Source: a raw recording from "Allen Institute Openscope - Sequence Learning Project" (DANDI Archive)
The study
Head-fixed mice on a running wheel passively watch three 2 s greyscale natural movie clips (A, B, C) during two-photon imaging of four visual areas at two depths each. Random-order sessions come before and after training on a fixed A-B-C sequence, to ask whether cortical neurons come to predict a learned sequence.

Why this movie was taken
It is one excerpt of many recordings, not chosen for what it shows. Awake male mouse 684475 (101 days, Cux2-CreERT2;Camk2a-tTA;Ai93 GCaMP6f), no earlier training on record, 66 min into a random-order session. Posteromedial visual cortex (PM), 275 µm deep. GCaMP6f in upper-layer excitatory neurons brightens when a cell fires. Left: fluorescence, fixed contrast. Right: same field as dF/F over each pixel's median in this clip, 0% black to +63% white; flickering speckle is noise, and steady brightness is removed. 142 frames, about 0.42 s apart (4 raw frames averaged), 0 to 59.26 s; 1.21 µm per pixel. Motion-corrected by the authors, smoothed; no bleaching correction. Stimuli change every 2 s (0.8, 2.8, 4.8 s...); grey screen starts at -1.2, 2.8, 6.8, 22.8, 36.8, 38.8, 42.8, 46.8 and 56.8 s. Mean running speed is 27-50 cm/s per 3 s bin, except 6 cm/s at 15-18 s.

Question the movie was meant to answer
Which cells change brightness, when, and is there any relation to the clips, grey screen or running?

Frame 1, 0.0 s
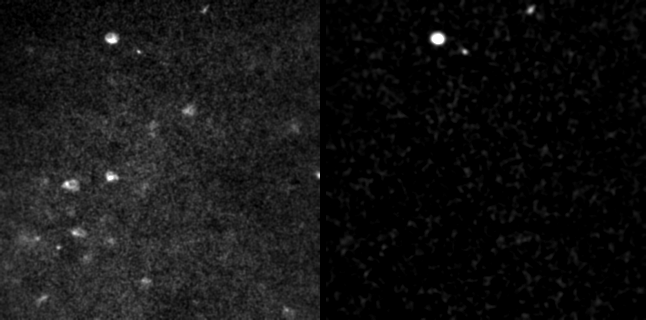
Upper-layer excitatory neurons of PM, a higher visual area, combine input from V1, other cortical areas and thalamus. When one fires, calcium enters through voltage-gated channels and GCaMP6f brightens within tens to hundreds of milliseconds, then dims over roughly half a second or more as calcium is cleared. In recordings from this same mouse line, imaging under population conditions missed most single spikes (PMC8060029), so a dark cell may still fire now and then. In PM, faster running goes with less activity on average during stimuli, although cells differ (PMC8967903). This mouse has no recorded training, so the clip probes responses to unpredictable clips, grey screen and locomotion before any sequence is learned.

Few cells are bursting now, 1.2 s into a grey screen while the mouse runs. One round soma is far above its own median and saturates the dF/F scale, so it has probably just fired a burst. A much smaller spot beside it and an elongated one farther off are also raised; they may be dendrites or the edges of out-of-focus cells, and a link to the bright soma is only a guess. Several other somata are bright in fluorescence yet absent from dF/F, so they sit near their usual level, which could reflect high indicator content or steady activity. A single frame cannot tie the active soma to grey, running or a preceding clip.

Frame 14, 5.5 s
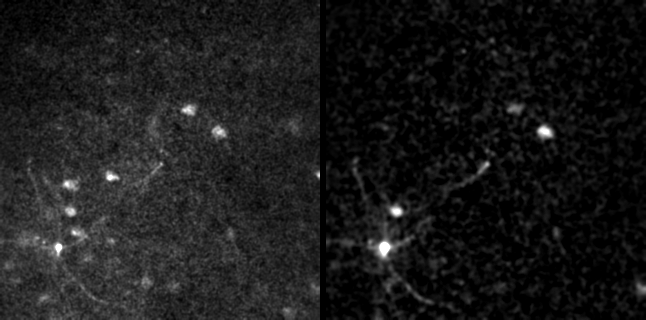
The PM neurons fire in turn rather than together, each signal lasting roughly one to three seconds. The first soma dims within about 0.8 s. During clip A an edge cell with a process lights up 0.5 s after onset and then a lower soma follows; the lower soma stays bright into grey, about 2.5 s in all. Another soma, with faint dendrites, is active through grey (3.8–4.6 s) and is fading by 5.5 s; such long signals suggest repeated spiking.

In clip C, which starts at 4.8 s, a different neuron is already bright at 5.0 s and saturates by 5.5 s, with processes extending over 100 µm. Back-propagating spikes opening dendritic calcium channels, as shown in mouse layer 2/3 cells (PMC8979587), probably explain this, though the farthest process could belong to another cell. A second soma brightens in step with it and a neighbour just above rises weakly; the slight diffuse rise may be neuropil activity.

The elongated structure is raised in both grey periods and gone mid-clip, a grey-response candidate. It and the small spot return without the first soma, weakening my suggested link. Running stays fast throughout, so speed alone cannot easily explain these turnovers.

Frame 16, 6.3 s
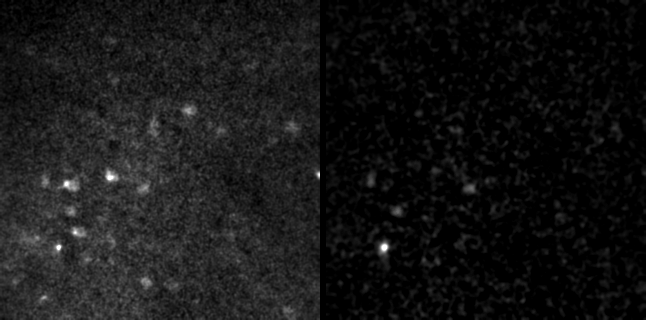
The network is falling back toward silence although clip C is still playing, so these cells probably fired briefly and calcium pumps, exchangers and buffers are now clearing the load. In the bursting neuron, the long processes are gone by 5.9 s while the soma stays saturated, then shrinks to a smaller bright core by 6.3 s. Thin dendrites, with more membrane per volume, probably clear calcium faster than a soma, and their weaker signal also sinks into noise sooner. The soma above it, active since the grey period, dims more gradually.

The upper soma collapses within one 0.4 s step, quick for a strong burst. Several structures vanish together, but steadily bright cells keep their brightness through these frames, so a brief axial brain shift is unlikely and the dendritic-calcium account stands.

A central soma rises weakly at 5.9 s and persists to 6.3 s, probably a few spikes; another faint spot appears only at 6.3 s. Because activity fell with stimulus type unchanged and running fast, the burst could be a response to clip onset or a particular scene, but one presentation cannot decide.

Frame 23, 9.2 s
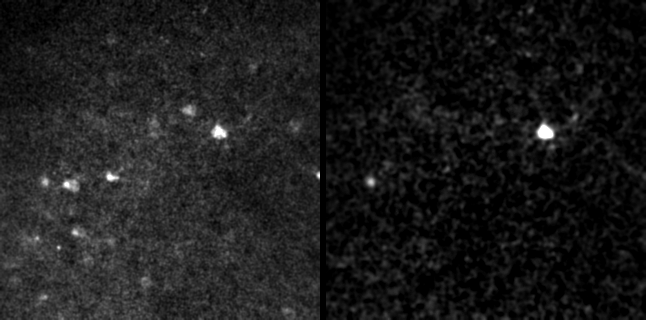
PM falls nearly silent as grey returns at 6.8 s, then other neurons take over around the next clip. The former bursting soma was already dimming during the clip and fades over about a second, consistent with calcium clearance after spiking has slowed or stopped. The weak central soma is gone by 6.7 s, so grey onset did not end either signal.

During grey, the elongated structure and the small spot brighten again by 7.6 s, persist to 8.8 s and almost vanish by 9.2 s. This third grey period in a row strengthens the grey-response candidate. They rise and fall together about 94 µm apart, and are probably neurites.

One soma rises faintly by 8.4 s and peaks near 8.8 s with a short process, so the new clip did not start its activity. Another saturates by 9.2 s, 0.4 s into clip C. It is the second soma that brightened at 5.0–5.5 s, after the previous C onset, so the same cell has now responded to C twice. The cell with the long dendrites shows only a faint signal this time and began it before onset, so C does not recruit the same group each time. Running stays fast throughout.

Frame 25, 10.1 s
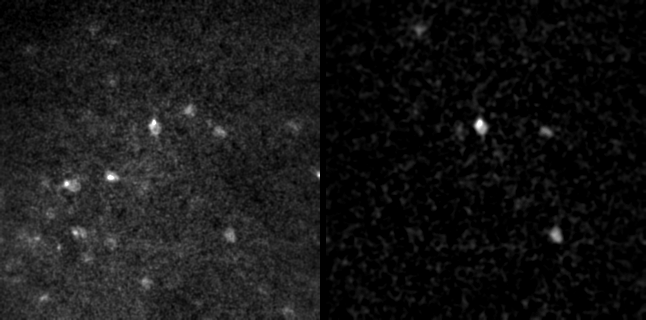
PM hands activity to a new pair of neurons partway through the same clip, so clip onset alone does not explain which cells fire. The soma that burst by 9.2 s is smaller but still strong at 9.7 s and only faint at 10.1 s. This graded fall probably means it stopped or slowed spiking while calcium was cleared. The soma that began firing in grey is already gone by 9.7 s.

Two well-separated somata then appear together by 10.1 s, about 1.3 s into the clip, after neither stood out at 9.7 s. The stronger is brightest at one pole, perhaps the base of a dendrite or an overlapping neighbour. A faint, diffuse spot near the far edge also rises.

Steadily bright somata barely change, so a brain shift is an unlikely cause. The paired onset fits shared input from a particular scene, but chance firing remains possible. Running stays fast and does not single out these cells.

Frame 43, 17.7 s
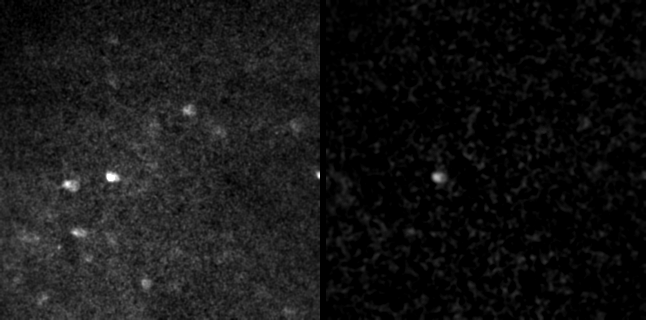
PM keeps firing sparsely through four clip changes without grey, and several cells repeat what they did in earlier showings. The soma still faint at 10.1 s, which burst by 9.2 s, saturates again at 11.3 s, so its earlier fall was a pause. Both bursts come 0.4–0.5 s after a C onset. The stronger cell of the 10.1 s pair subsides by 11.3 s, then brightens again at 11.8–12.2 s, 1.0–1.4 s into the second C, close to its earlier delay. A scene in C therefore probably drives it.

Hardly any cell is raised at 12.6 s. In clip A a lower soma is modestly active at 13.9 s and a corner soma at 14.3 s. In the next A the corner soma returns at 16.0–16.4 s and another lower soma nears saturation. That cell and, more weakly, the edge cell were both active in the first A at 1.3–2.9 s, when the mouse ran fast. A late A scene thus explains them at least as well as the slowing of the wheel.

A steadily bright central soma rises at 16.4 s, saturates just as B starts and remains raised at 17.7 s. It had shown nothing comparable before, so it may follow slowing; spontaneous firing is also possible. Neighbouring bright somata change little, which argues against an axial shift.

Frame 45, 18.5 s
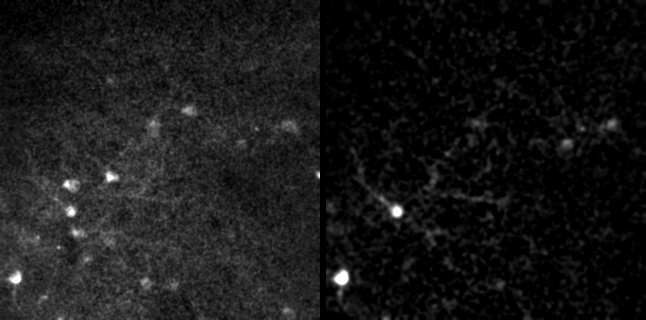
PM leaves its near-silence late in clip B, and the switch falls around the time the mouse resumes fast running. A soma near the lower edge is strong by 18.1 s and saturates with a short process by 18.5 s, so it probably kept spiking. A second soma, faint or absent at 18.1 s, then saturates with a dendrite-like process reaching roughly 100 µm, consistent with back-propagating spikes admitting dendritic calcium. It is the cell that was active through the grey at 3.8–5.5 s, with the same faint dendrites, so its burst does not need a change of speed. Fainter branches farther off may belong to it or to other cells, and two distant somata rise modestly.

The central soma raised during slowing persists at 18.1 s and is nearly back to its usual level by 18.5 s, which leaves it a slow-running candidate on a single pause. Rising arousal could recruit the others, but a late scene of B is equally possible, since 3 s speed bins cannot time the restart. Steadily bright cells keep their brightness while the neurites appear, so an axial shift is unlikely.

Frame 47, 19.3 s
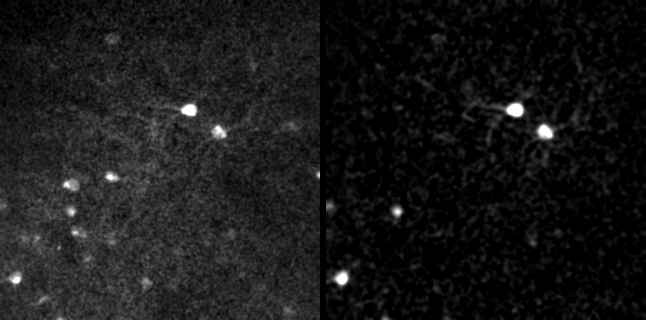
PM switches to a different pair of neurons just after clip C starts at 18.8 s, while the previous burst winds down. In the earlier bursting cell, the long processes vanish by 18.9 s with the soma still saturated, and by 19.3 s the soma is a smaller, dimmer core. This repeats the order seen near 6 s and fits calcium fading first from thin dendrites. The soma near the lower edge declines little, so it probably kept spiking longer; the two modestly raised distant somata fade.

Two neighbouring somata, 46 µm apart and neither standing out at 18.9 s, both saturate by 19.3 s, about 0.5 s into C. The lower one is the cell that fired 0.4–0.7 s after the C onsets at 4.8, 8.8 and 10.8 s, so it has now answered all four showings of C. The upper one, which extends a dendrite-like process, rose weakly beside it in the first of these and was silent in the other two. Drive from an early scene of C is therefore the best account of the lower cell, with a less dependable input to the upper one. Restored running does not explain the earlier responses.

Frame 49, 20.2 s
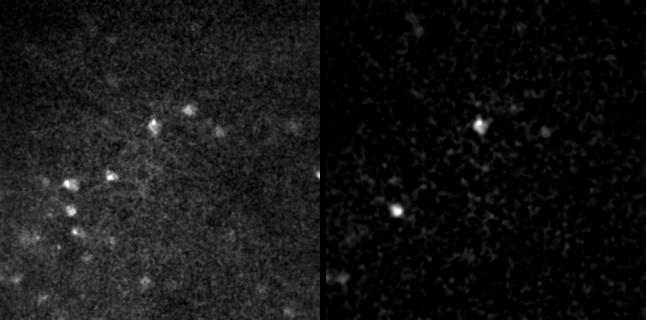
PM passes activity to another neuron late in clip C, while the onset pair falls silent under an unchanged stimulus. The upper cell of that pair drops from saturation to a weak soma signal and loses its dendrite by 19.8 s, whereas its neighbour is still moderately bright then and only faint at 20.2 s. They rose together but decay differently, so the neighbour probably fired a little longer or clears calcium more slowly. The soma near the lower edge fades over the same steps, as expected once spiking slows.

A third soma near the pair appears faintly at 19.8 s and strengthens by 20.2 s, about 1.4 s into the clip. It is the stronger cell of the 10.1 s pair, which also fired 1.0–1.4 s into C twice before, so a late scene of C probably drives it. Within one clip, different cells thus mark an early and a late moment. The cell that burst at 18.5 s stops declining and rebrightens, so it probably resumed spiking. These opposing changes argue against one global cause, such as arousal.

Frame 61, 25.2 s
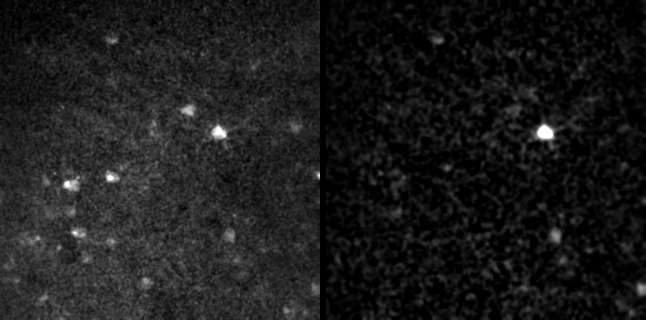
PM continues to rotate activity among a few neurons, but the elongated structure and the small spot stay tied to grey. They are absent at 22.7 s, bright at 23.5–24.4 s, and gone by 25.2 s, after clip C has begun. All four grey periods so far have brought this signal, and the long stretch of clips between brought none. They are probably neurites of a grey-responsive cell, perhaps released from suppression by the clips. Running stays fast, so speed does not explain the pattern.

The cell that rebrightened at 20.2 s dims by 21.9 s, saturates again at 22.7 s, then wanes through grey. This burst comes 1.9 s into B, close to the 1.7 s delay of its burst in the previous B, so a late B scene may help drive it. Its burst, and the faint rise in the soma above it, precede grey, so grey did not start them. A soma beside them strengthens during grey.

The longer-lasting cell of the 19.3 s pair saturates by 21.4 s, 0.6 s into B, and again at 25.2 s, 0.4 s into C. All its strong bursts so far follow the start of C or B within a second, and no A start has evoked one. The late-C cell is silent during B.

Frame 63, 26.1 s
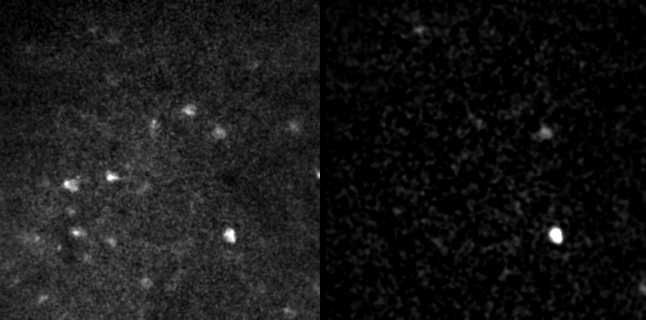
PM passes activity from one neuron to another within a single C clip, and the two overlap briefly. The cell that burst 0.4 s after onset still saturates dF/F at 25.6 s, but its raw fluorescence is already lower, and by 26.1 s only a weak soma signal remains. A decline over about 0.8 s fits a short burst followed by calcium clearance.

A lower soma, faint at 25.2 s, saturates by 25.6 s and stays saturated at 26.1 s, about 1.3 s into the clip, so it probably kept spiking. It is the second member of the 10.1 s pair, which also fired by 1.3 s into C, but it stayed quiet in the C clips between, so its response is occasional. Its former partner, the late-C cell, is not clearly raised this time. Since one cell rises while the other falls, and steadily bright somata barely change, a shared arousal signal or brain shift is unlikely.

The elongated structure and its companion spot stay dark. Of two other weak spots, one lies at the soma that was bright at 0.0 s and the other is the diffuse spot seen with the 10.1 s pair.

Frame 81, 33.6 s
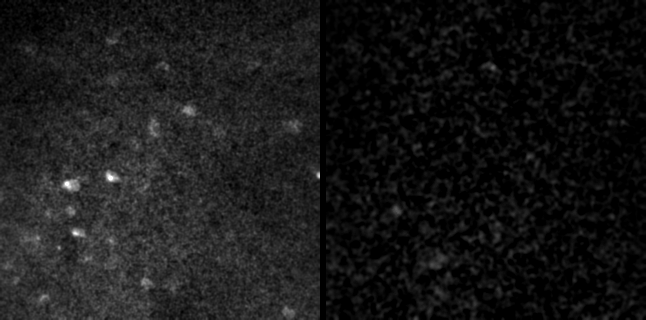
PM stays sparse through several seconds of uninterrupted clips, and the strongest events repeat earlier cell-and-clip pairings. The lower soma saturated at 26.1 s is near baseline by 27.3 s. At that time, 0.5 s into a second successive C, both cells of the 19.3 s pair rise only weakly, so the onset cell answers this repeat far less than the showing before. At 28.2 s the late-C cell bursts, 1.4 s into the clip, accompanied weakly by the central soma seen at 5.9 s; both are gone by 28.6 s. This is its fourth C response at nearly the same delay, with two showings missed.

In A, the corner soma brightens modestly at 30.3 s, 1.5 s after onset, as it did in all three earlier A clips. Fast running alone does not keep cells firing, since little else stands out.

By 32.4 s, 1.6 s into B, the cell with the spreading dendrites saturates again, its processes reaching more than 100 µm. Nothing was raised there 0.4 s earlier. It has now burst late in three B clips out of three, although it has also fired in grey and in C. By 32.8 s the processes are gone while the soma is still bright, as expected if dendritic calcium fades first. At 33.6 s, 0.8 s into C, the onset cell is silent, its first clear failure.

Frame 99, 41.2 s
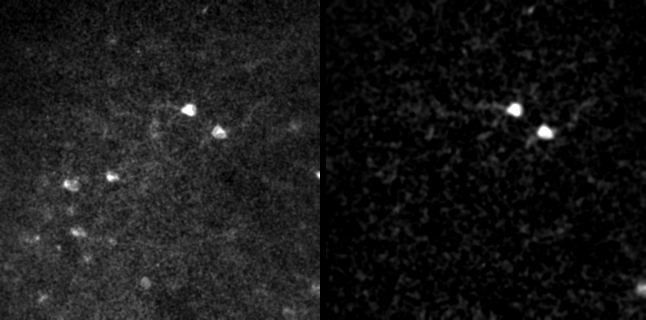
PM rotates activity through several small groups across clip, grey and clip again. At 34.0 s the late-C cell brightens 1.2 s into C, together with a few scattered somata. In A, which starts at 34.8 s, a lower soma leads at 35.3 s and the upper cell of the 19.3 s pair nears saturation by 35.7 s, 0.9 s after onset and without its neighbour, so it is not specific to C. Four or so somata, among them the corner soma, are raised at 36.1 s.

The soma seen first at 0.0 s saturates at 36.6 s, just before grey, and other cells join it at 37.0–37.4 s, so grey onset did not start this group as a whole. Most have faded by 38.7 s. By then the cell with the spreading dendrites saturates; it dims by 39.9 s, all without leaving grey.

By 41.2 s, 0.4 s into C, both cells of the 19.3 s pair saturate, one with a process, at nearly the delay they had then. This supports input tied to an early scene of C.

The elongated structure and the small spot brighten at 37.4–37.8 s and again at 39.5–40.3 s, dipping around 38.7–39.1 s where one grey period follows another, and linger weakly into the clip. Steady cells do not dim during the dip, so the grey signal probably fluctuates by itself. Running stays fast.

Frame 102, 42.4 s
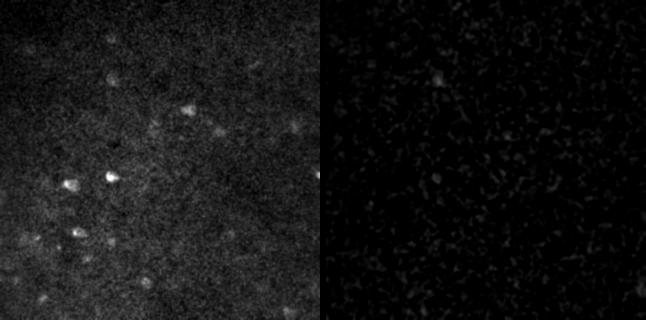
PM falls back toward silence while clip C is still playing, so the pair's burst is brief and ends before grey returns at 42.8 s. The upper neuron loses its process and drops below saturation by 41.6 s, while its neighbour still saturates dF/F. Both are weak by 42.0 s and gone by 42.4 s, as expected once spiking stops and calcium is cleared.

The same order followed the 19.3 s burst: firing about 0.5 s after onset, the upper cell falling first, and both nearly silent about a second later. Both clips were C. This repetition strengthens the case for shared clip-driven input, with the neighbour firing slightly longer or clearing calcium more slowly, and makes an axial shift a weaker explanation. The late-C cell is missing this time, so a C showing does not always bring the same followers.

A soma at the field edge fades alongside them; it was also raised at 5.5 and 25.2 s, each time early in C. A distant soma rises only weakly by 42.4 s, perhaps a few spikes late in the clip. Running stays fast, so it does not explain the decline.

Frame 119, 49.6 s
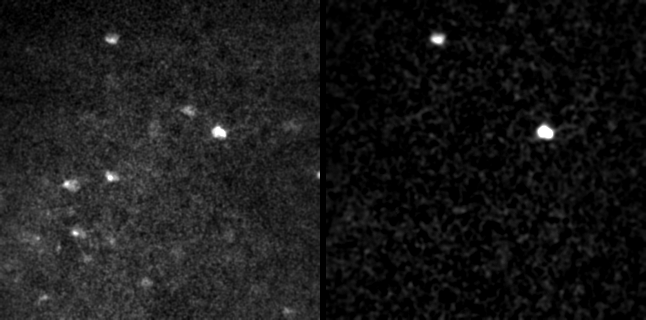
PM stays sparsely active across grey, B, grey and C, and the main bursts again fall early in clips. At 45.4 s, 0.6 s into B, the lower cell of the 19.3 s pair saturates without its neighbour, as it did in the B at 21.4 s. By 46.7 s, 1.9 s into B, the cell with the spreading dendrites brightens, its fourth late-B response in four showings. It is already fading as grey starts.

The upper soma, the one seen first at 0.0 s, is absent at 46.2 s and moderately active from 47.1 to 48.3 s in grey. It falls to baseline at 48.8 s, then rises again to near saturation by 49.6 s, so these are two separate events and the second begins with C. The onset cell is also near saturation at 49.2 s, 0.4 s into C, and saturates at 49.6 s.

The elongated structure is bright 0.9 s into the first grey, lingers at 45.0 s and is gone by 46.2 s. In the next grey it is missing at 0.3 s and weak at 1.1–1.5 s, its poorest grey response so far. A field-wide diffuse rise starts 0.4–0.6 s into both B and C and is absent in grey, which fits clip-driven neuropil activity. Running stays fast throughout.

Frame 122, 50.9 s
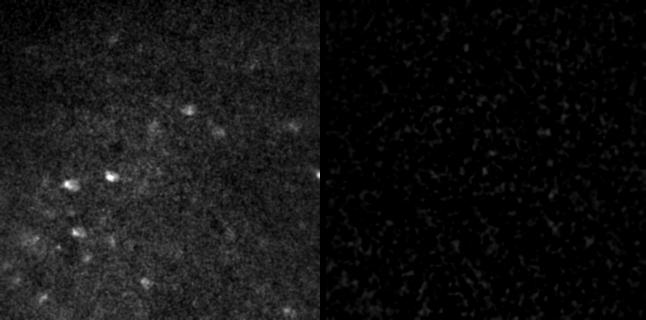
PM returns to near-silence by the end of clip C, after a brief, weaker handover to other neurons. The two bursting somata dim together: the stronger falls from saturation to a small core by 50.0 s, and only traces of both remain at 50.4 s. Spiking has probably slowed or stopped while calcium is cleared.

A central soma, inconspicuous at 49.6 s, rises by 50.0 s, 1.2 s into the clip and brightest at one pole. It is the late-C cell, the stronger member of the 10.1 s pair, and once again it follows the onset cell at its usual delay. Its partner at 10.1 s also rises faintly. Early and late cells have thus fired in order within several separate showings of C, consistent with responses to successive scenes. Another soma and a diffuse patch rise faintly, perhaps a few spikes and neuropil input, then fade before the central cell.

By 50.9 s the background is dimmer too, while steadily bright somata remain, arguing against a large brain shift. The next clip is only 0.1 s old, probably too early to show a response. Running stays fast.

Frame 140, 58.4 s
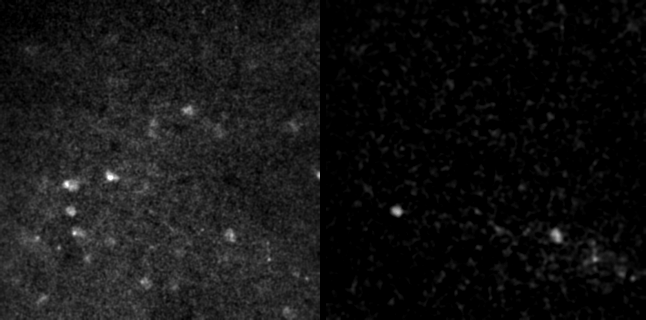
PM passes through weak clip responses to strong bursts that span B, A and the final grey period. In a second successive C, both cells of the 19.3 s pair rise only weakly at 51.3 s and the late-C cell weakly at 52.1 s, each at its usual delay. As at 27.3 s, the onset cell answers a repeated C less strongly. It is weak again at 53.4 s, 0.6 s into B.

A soma at the lower edge saturates by 53.8 s, 1.0 s into B, and another above it by 54.2 s, so later scenes or spontaneous firing fit better than onset. The cell that had burst late in four B clips stays silent in this one.

In A, a soma seen at 13.9 s brightens at 55.9 s and the corner soma at 56.3 s, 1.5 s after onset, as in every earlier A. A third, lower soma saturates by 56.3 s, stays bright into grey and is gone by 58.4 s; it also fired late in A at 1.7 and 16.0 s, so grey did not start it. The cell that skipped B appears at 57.2 s and peaks at 57.6 s, 0.8 s into grey, so neither B nor grey accounts for it alone.

The upper cell of the B burst is active again in grey by 58.0 s. Spots beside it reappear at 56.7 s, before it does, so they are not clearly its neurites. Running stays fast.

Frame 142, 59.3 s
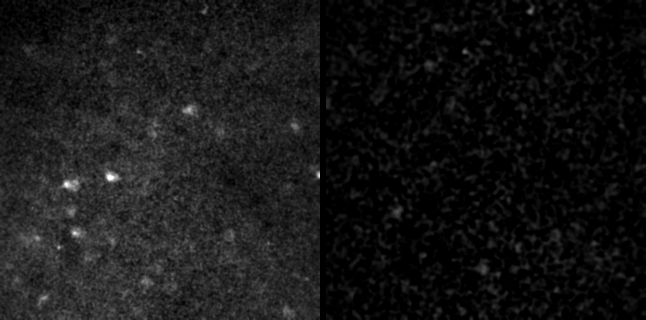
PM ends close to silence, as both strong grey-period signals decay without a new burst replacing them. The cell with the spreading dendrites and the upper cell of the last B burst both dim by 58.8 s. One is only faint and the other lost in noise at 59.3 s, so spiking has probably slowed or stopped while calcium is cleared. Their decline begins before A, due at 58.8 s, could act, so clip onset did not start it.

The elongated structure and the small spot stand out only at 58.8 s, as grey ends, and linger weakly into A. They have now brightened in all nine grey periods, clearly in eight, with delays from about 0.5 s to this late 2 s. Another soma appears in that same frame, but steadily bright cells do not change, so an axial shift is unlikely.

About 0.5 s into A, the onset cell of the 19.3 s pair shows no burst. None of the seven A onsets has evoked one, whereas seven of ten C onsets and two of five B onsets did so strongly. Its silence here therefore supports a preference for clips C and B over a response to clip change as such. Running stays fast.

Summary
Upper-layer PM neurons integrate visual and other cortical input. When they spike, calcium enters and GCaMP6f brightens, then fades as calcium is cleared; many single spikes are probably missed in this mouse line (PMC8060029). Detected activity stayed sparse and rotated among cells, with signals lasting about one to three seconds. Many rotations repeat with the stimulus. One cell burst 0.4–0.8 s after C began (5.5, 9.2, 11.3, 19.3, 25.2, 41.2 and 49.6 s) and twice after B (21.4, 45.4 s). A neighbour joined it strongly at 19.3 and 41.2 s. A central cell followed 1.2–1.4 s into C (10.1, 12.2, 20.2, 28.2, 34.0, 50.0 s, weakly 52.1 s). A corner soma rose modestly 1.2–1.6 s into A. A cell with dendrites over 100 µm long burst at 18.5, 22.7 and 32.4 s, late in B. Others fired once or irregularly. Steadily bright somata changed little, so brain movement explains little of this.

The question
Largely yes. Of 49 active sites, 17 follow the real clip order better than 95% of shuffled orders, and none follows another recording's order. For C, the onset cell responded strongly to 7 of 10 showings and weakly to two; the central cell to 7 of 10, and clearly to no other stimulus. For A, the corner soma responded to all six showings seen long enough, and to nothing else; a lower soma fired late in three (1.7, 16.0, 56.3 s). For B, the long-dendrite cell burst late in 4 of 5 but also in grey and C, so it is not selective. For grey, an elongated structure and a small spot brightened in all nine periods, weakly in one, usually 0.5–1 s after onset. Running slowed only once; a central soma's rise (16.4–18.1 s) is suggestive. One minute gives few repeats, and eye movements are not shown.

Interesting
1. Early and late cells fire in order within C, as at 9.2 and 10.1 s, 19.3 and 20.2 s, 49.6 and 50.0 s. In mouse V1, cells likewise fire in sparse, well-timed movie episodes (PMC8397750). Confidence is moderate to high. Averaging all showings with eye tracking, then scrambling scenes, would test it.

2. The onset cell was weaker when C followed C, slightly at 11.3 s and markedly at 27.3 and 51.3 s. Adaptation, or a smaller visual change at the join, could explain this. Confidence is low to moderate, because it also failed at 32.8 s after B. Comparing all C–C pairs with other transitions would test it.

3. The two grey structures, 94 µm apart, rise together (correlation above 0.9). They are probably neurites of one neuron released from suppression by the clips, or separate processes sharing input. Confidence is high for the grey link, low for its cause. Volumetric tracing and graded contrast would separate these.

